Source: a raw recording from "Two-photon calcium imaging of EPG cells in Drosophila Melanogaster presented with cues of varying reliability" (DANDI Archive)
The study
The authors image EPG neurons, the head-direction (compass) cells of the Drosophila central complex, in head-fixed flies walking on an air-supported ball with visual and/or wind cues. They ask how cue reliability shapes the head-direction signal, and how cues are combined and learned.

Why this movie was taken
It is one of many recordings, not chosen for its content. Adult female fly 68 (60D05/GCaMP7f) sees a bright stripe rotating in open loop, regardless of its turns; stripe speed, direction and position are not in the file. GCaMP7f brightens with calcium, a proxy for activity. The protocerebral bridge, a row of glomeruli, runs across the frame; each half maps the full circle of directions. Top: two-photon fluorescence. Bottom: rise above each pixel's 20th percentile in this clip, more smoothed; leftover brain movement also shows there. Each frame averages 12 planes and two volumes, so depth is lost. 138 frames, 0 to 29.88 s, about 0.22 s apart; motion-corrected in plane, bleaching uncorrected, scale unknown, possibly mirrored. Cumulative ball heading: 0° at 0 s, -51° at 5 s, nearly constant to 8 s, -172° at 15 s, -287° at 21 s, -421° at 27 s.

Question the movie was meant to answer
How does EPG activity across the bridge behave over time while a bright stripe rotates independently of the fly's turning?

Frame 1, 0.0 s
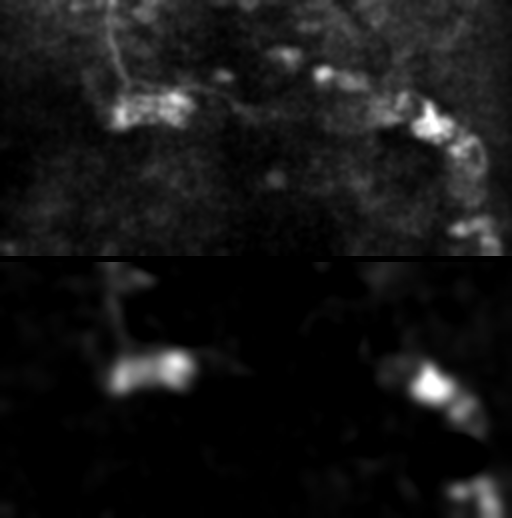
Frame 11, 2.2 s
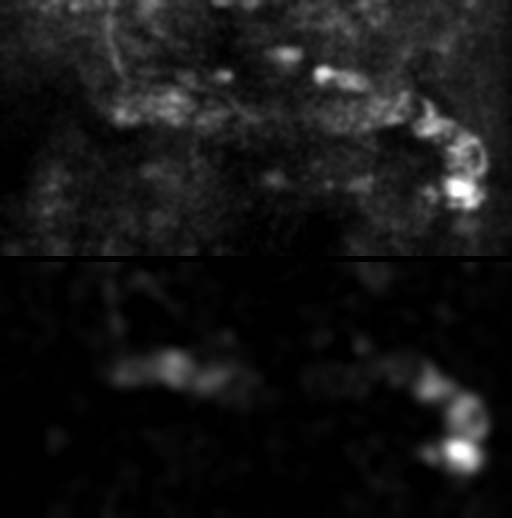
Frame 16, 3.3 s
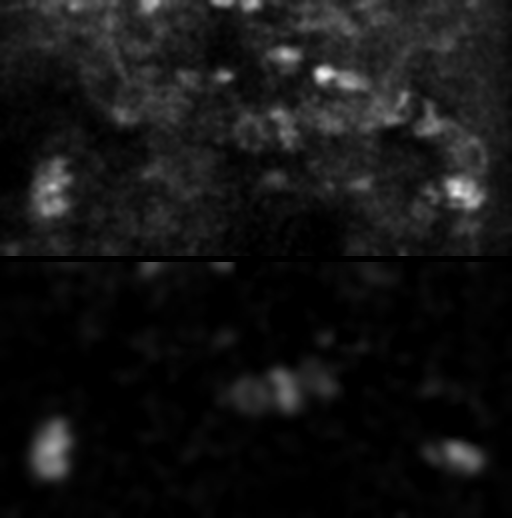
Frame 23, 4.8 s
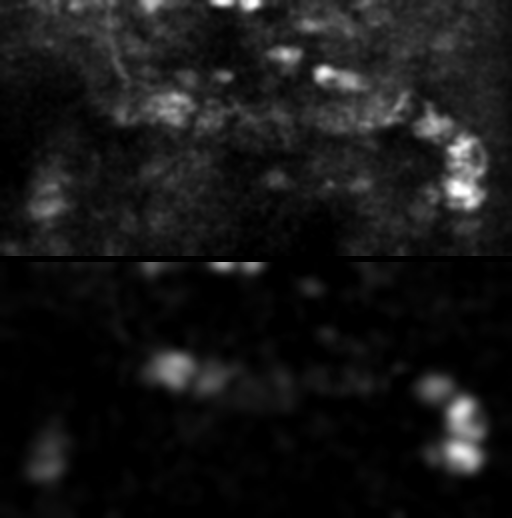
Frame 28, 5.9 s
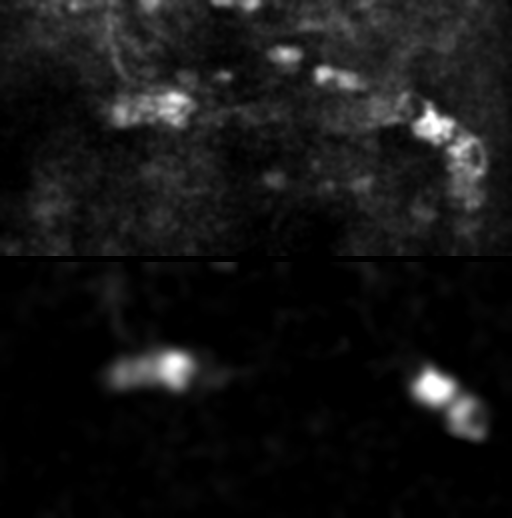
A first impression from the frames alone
At the same point of each cycle the bump either reverses or passes through, and brisk turning at that point predicts which. Seen: at about 0.7 and 5.9 s the bump reaches the mid-bridge direction opposite the seam and turns back, so it oscillates over part of the map. At about 11.8-12.6, 17.9-18.8 and 23.3-24.6 s it reaches the same direction, passes through to the medial glomeruli and then goes on to the seam. From the heading values in the notes, the fly barely turns at the two reversals but turns about 30-50°/s at the three pass-throughs. The rhythm (about 5.7 s) does not shift. Known: PEN cells push the bump during turns. Inference: the periodic input, probably the stripe, fixes the timing, while a brief self-motion push at an unstable point chooses the way round, turning oscillation (no net winding) into rotation (about one turn per cycle). Net turning (about one turn from 8 to 27 s) is too small to supply the roughly three windings by plain integration. There are only five decision points, so this is a lead.

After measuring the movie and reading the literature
Compass bump switches route once, near turning onset
In one 30-second recording, activity in a fly's compass neurons swung back and forth about every 5.7 seconds, probably driven by a circling stripe; once, at about 11 seconds and shortly after the fly began turning steadily, it moved to the other side of the compass map, and the cause of that single switch is not known.

The tests that would decide this finding could not be run: the stripe log is absent, heading is given once a second, and only half of the 60 s block is here. What follows is therefore one switch in one movie of one fly.

The seen part is solid. The bump reaches the seam of the map at 3.9, 9.4, 15.3, 20.9 and 26.8 s, both halves agree, and motion is negligible. Before 10 s it returns along the R7-8 side in 2 of 2 mid-map visits; after 11 s it continues through R3-4 in 3 of 3. At 10.7 s a second peak rises at R4 while the older one passes R7-8, and they merge at R5-6 by 11.6 s.

The first reader's step from oscillation to rotation does not hold. In 3 of 3 later seam visits the bump also turns back, and activity is then handed from R4 to R7 across about 135° with two peaks present. Net winding is near zero in 4 of 4 cycles, though 10 of 45 later leave-one-out tests give about one turn either way, so the later direction is uncertain.

Turning as the chooser is not supported. Mean turning was faster in the three later visits (21-28°/s against 0.4), and side correlates with turning over the clip (r = 0.59). But within the later epoch r = -0.14, one arrival was at 3.5°/s, and a 40° turn at 3-5 s changed nothing. In the two faster movies of this fly winding does not follow turning, though those decodes are weak.

Cause is untested. A lasting change of the stripe-to-compass map at turning onset, and a sustained self-motion bias, are about equally likely. The first fits published work: turning raises dopamine that reshapes this map, and bumps often mistrack an open-loop bar (PMC9729112). The handover resembles known jumps for shifts above 90° (PMC9286743). Plane averaging and two-volume averaging are unlikely to create peaks in separate glomeruli of both halves lasting several frames; slow calcium decay may lengthen the overlap, and split frames also occur in the fly's other movies.

The source paper's Methods describe these blocks, and Extended Data Fig. 7 (bottom) may plot them; it was not available. What remains new is a single example of a route switch at constant rhythm. Aligning both blocks at this speed to the stripe log would test it.

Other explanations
1. Sustained self-motion bias or accumulating heading offset, no plasticity (0.35 as cause of the switch). For: steady one-way turning from 10 s. Against: seam timing does not shift; bump velocity unrelated to heading velocity (r = 0.09, n = 97); adding a turning term did not improve the better driven-phase fit (0.337 both), although for the other drive direction it did (0.401 to 0.352); all fits were poor and had at most ten starts.
2. Reader's brief turning push at an unstable point (0.12). For: faster mean turning in 3 of 3 later visits; r = 0.59 over the clip. Against: slow arrival at 17.0 s; r = -0.14 within the later epoch; winding undefined; confounded with time.
3. Stripe changed direction near 10 s (0.08). The log is absent; the Methods describe constant-speed blocks without stating direction.
4. Stripe unseen behind the fly, so the bump lapses and jumps (contributor to the handover, 0.3). PMC9729112 treats 150-210° as unseen. Does not explain the switch.
5. Calcium decay or averaging. Slow GCaMP decay can lengthen the overlap of two peaks. Averaging two volumes (0.22 s) is too short for an overlap lasting about four or more frames. Averaging 12 planes could mix depths, but peaks lie in separate glomeruli in plane and in both halves. Glomerulus borders and per-glomerulus scaling were my choices and affect winding. Motion 0.02.

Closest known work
Nearest: PMC9729112 (opened in passages). EPG bump imaged while a bar rotates in open loop; it says the bump often does not track the cue accurately, probably through conflict with self-motion, and that turning-linked ExR2 dopamine makes the map more one-to-one. Same: mistracking and a turning-linked plasticity signal. Differs: about 18°/s; the passages read describe no switch of route. Left as new: one example of a route switch at a steady rhythm.
PMC9286743 (opened in passages): model in which shifts above about 90° make the bump appear at the new site before fading at the old, said to match Kim et al. 2017. Same: the handover here. Differs: imposed stimulation.
PMC12321575 (opened in passages): data source; open-loop stripe blocks; learning rate tied to turning; event not found.
PMC11349202 (opened in passages): model of two-bar ambiguity; cites skipping over half the population in flies. Different stimulus.
PMC5440168 (opened in passages): PEN turning signals move the bump, the reader's mechanism; no open-loop test found in the passages.
PMC12724720 (opened in passages): octopamine and head-direction plasticity; related mechanism only.

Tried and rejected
Steady winding: not shown (0 of 4 cycles with the standard decode), but 10 of 45 later leave-one-out values were near +1 or -1. Driven-phase models: poor fits, not decisive. Whole-clip correlation of side and turning: strong (r = 0.59) but carried by the single epoch change; r = -0.14 within 10-26.5 s. The r = 0.74 within 0-10 s is not evidence on choice of side because R3-4 is nearly silent then (mean 0.09). Split peaks as a special feature of this clip: dropped, since the other two movies of the fly also have flagged frames. Motion and bleaching: rejected.

